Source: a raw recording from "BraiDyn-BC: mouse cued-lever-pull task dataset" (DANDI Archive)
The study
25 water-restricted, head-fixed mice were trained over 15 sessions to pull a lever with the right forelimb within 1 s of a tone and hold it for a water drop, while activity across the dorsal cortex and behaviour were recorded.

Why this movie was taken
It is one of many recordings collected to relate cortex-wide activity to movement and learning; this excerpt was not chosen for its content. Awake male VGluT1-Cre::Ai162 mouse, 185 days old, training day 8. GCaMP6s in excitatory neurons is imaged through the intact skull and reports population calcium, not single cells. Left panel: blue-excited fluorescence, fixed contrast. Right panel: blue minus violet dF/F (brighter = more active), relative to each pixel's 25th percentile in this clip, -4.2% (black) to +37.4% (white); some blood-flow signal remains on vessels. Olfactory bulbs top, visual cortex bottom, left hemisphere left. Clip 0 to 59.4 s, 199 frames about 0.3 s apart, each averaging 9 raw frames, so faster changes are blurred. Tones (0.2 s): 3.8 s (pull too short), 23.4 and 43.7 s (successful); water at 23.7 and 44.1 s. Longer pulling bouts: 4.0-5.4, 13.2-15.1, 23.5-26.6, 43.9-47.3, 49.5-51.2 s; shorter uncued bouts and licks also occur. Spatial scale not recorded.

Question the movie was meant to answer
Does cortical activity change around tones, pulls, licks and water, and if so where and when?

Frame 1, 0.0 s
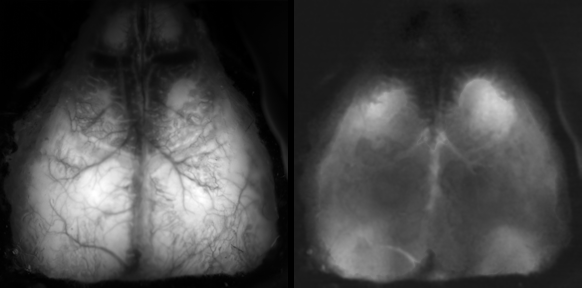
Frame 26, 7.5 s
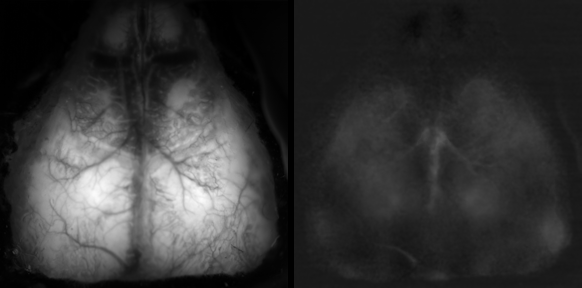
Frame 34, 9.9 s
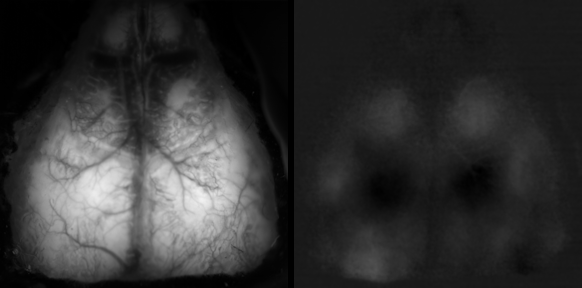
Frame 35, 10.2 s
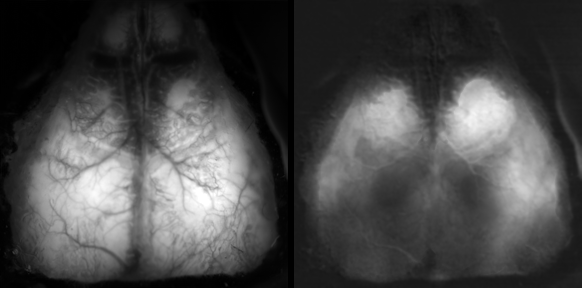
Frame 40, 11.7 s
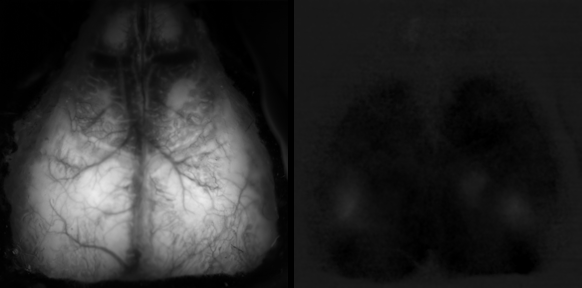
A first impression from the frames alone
Pull onsets fall into two classes: vein-bright and vein-dark. Seen: at some onsets the sinus, its forked tributaries and the left posterior vein outshine the tissue beside them (0.0, 7.5, 23.7, 28.8, 44.1 s; the notes add 40.2 and 49.8 s). At others the cortex bursts strongly while the sinus stays no brighter than, or darker than, cortex (13.2-13.5, 18.9, 31.5, 55.8 s). Both classes include uncued pulls, and both appear within one frame step. A vascular by-product that scaled with neuronal activity should be largest in the biggest bursts, yet those lack it. The notes place the largest load-sensor movement at 14-16 s, after a vein-dark onset, so simple body motion does not obviously explain it. Inference: a fast pressure or brain-displacement event, such as trunk or abdominal bracing, may accompany only some pulls, which would mark two ways of making the same lever movement. The vein-bright class could also inflate apparent cortical activation at the cued pulls.

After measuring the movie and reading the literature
Head veins briefly brighten during some movements
In one mouse's recording, the large veins over the brain brightened for about a third of a second at lever pulls, probably because they briefly held less blood, and by widely varying amounts that did not follow the size of the brain-activity burst.

What could not be tested comes first: vessel diameter, pressure, posture, lever kinematics and full-rate violet were unavailable, so the cause of the flashes is inference.

The flashes themselves are real in this movie. At several onsets the superior sagittal sinus, its forked tributaries and the left posterior vein brighten for one to three frames. I rebuilt violet by undoing the left panel's gamma and subtracting the right panel. Damping of dim pixels and camera offset could fake a violet rise, so I measured them in vein-dark bursts. They explain part, but 6 of 6 strong flashes keep a violet excess of 6-11% in the vein and 4-6% in the sinus. Maps are one-signed and vessel-shaped. Less absorbing blood over the tissue is the likely reading.

In this movie the flash does not increase with cortical activity (rho -0.29 vein, -0.08 sinus). This does not generalise: it follows burst size in both #124 movies (rho 0.63 and 0.90).

Two classes are not supported. A sinus rise above quiet-time levels occurs at 16 of 16 measurable onsets. Left-vein amplitudes run from 0.6 to 11.7%, with a suggestive, non-significant gap (p 0.06-0.20, n=17). At 13.2 and 18.8 s a modest flash comes later, near the first lick.

Across movies, average sinus violet rises at pull and lick onset in 5 of 5 awake recordings from three mice (0 of 180 circular shifts as large), and fast events were not evident in 1 of 1 anaesthetised. Individually only 17 of 57 pull onsets in the four other awake movies exceed quiet-time rises, and image shift correlates with the signal there by up to 0.5. The event occurs without a pull in 2 of 2 lick-only bouts in #124 day 8, yet 6 of 8 lick-only bouts overall are weak. Neither pull nor lick defines it.

Processing matters. The nine-frame average hides the true time course and probably lowers peaks; percentile baselines and subtraction set the displayed contrast. They could shift amplitudes and the apparent gap, but would not draw vessel-shaped flashes in the left panel. A 60 s excerpt cannot settle bimodality.

The kind is known. Large veins draining to the sagittal sinus lose haemoglobin when mice start to walk, irrespective of locomotion size (PMC11931294). Most dural vessels constrict in locomotion (PMC4181491), and GFP brightens by occlusion (PMC12119086). The source passages searched do not mention it. What is left as new is a variable form in a seated pull-and-lick task, chiefly one session of one mouse.

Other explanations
Image motion or defocus: in the main movie unlikely (one-signed maps, SD 0.05 px), 10%; not excluded in the others, where |r| reaches 0.5. Display damping or offset leak of blue into rebuilt violet: measured, explains part; 5% for the main flashes (vein-dark bursts show little), more plausible for small rises in #124. Two pull strategies with or without bracing: 16 of 16 onsets carry some event, and 2 of 2 lick-only bouts in #124 day 8 have it without a pull, against; the gap (p 0.06-0.07) for; 12%. Lick or jaw driven: main lick-onset average is sharper (3.84, 3.63, 0.80) than the pull average (1.89, 4.32, 1.71), but 6 of 8 lick-only bouts elsewhere are weak; 20%. By-product of cortical activity: no in main, open in #124; 5% for main. Calcium beside veins: violet rise argues against; 2%.

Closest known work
Nearest: PMC11931294 (opened): fast early HbT decrease in large veins of the sagittal sinus and in meningeal veins at locomotion onset in awake head-fixed mice, decrease not scaling with locomotion size. Same: vessels, sign as inferred, onset timing. Differs: treadmill locomotion and HbT spectroscopy; here lever-pull or lick bouts, GCaMP fluorescence, strong bout-to-bout variation. It also cites sharp constrictions of veins near the sinus in awake mice, not tied to behaviour (Zhang et al., not opened). PMC4181491 (opened): most dural vessels constrict in locomotion (-11.2%), some do not; the later Gao and Drew work on pressure is known only through PMC11931294. PMC12119086 (passages): GFP brightens about 1% at locomotion onset by haemodynamic occlusion, the sagittal sinus suspected near the midline. Left as new: the task, and the large variation between bouts in one session.

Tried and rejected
Discrete classes (mixture and gap tests not significant). Strict pull locking (2 of 2 lick-only events in #124 day 8). Strict lick locking (6 of 8 lick-only bouts weak: 4 of 4 in #124 day 12, 2 of 2 in #130). Pull duration (rho 0.44, p=0.08). General independence from burst size: withdrawn, it holds only in main. 'Same event in all awake movies': narrowed to an average effect, 17 of 57 onsets individually. Correction: the earlier report gave the cued ranks as 1, 2 and 4; they are 1, 2 and 4 with 11.3 above 11.2, that is 11.7, 11.3, (11.2 uncued), 10.7; the ranks 1, 3, 4 in novel_case should read 1, 2, 4. 63 d1 lick contact from 3.8 to 30.2 s left licks and pulls unseparated. The first shift calculation failed and was rerun. Searches on abdominal coupling and lick-related venous signals found nothing closer.

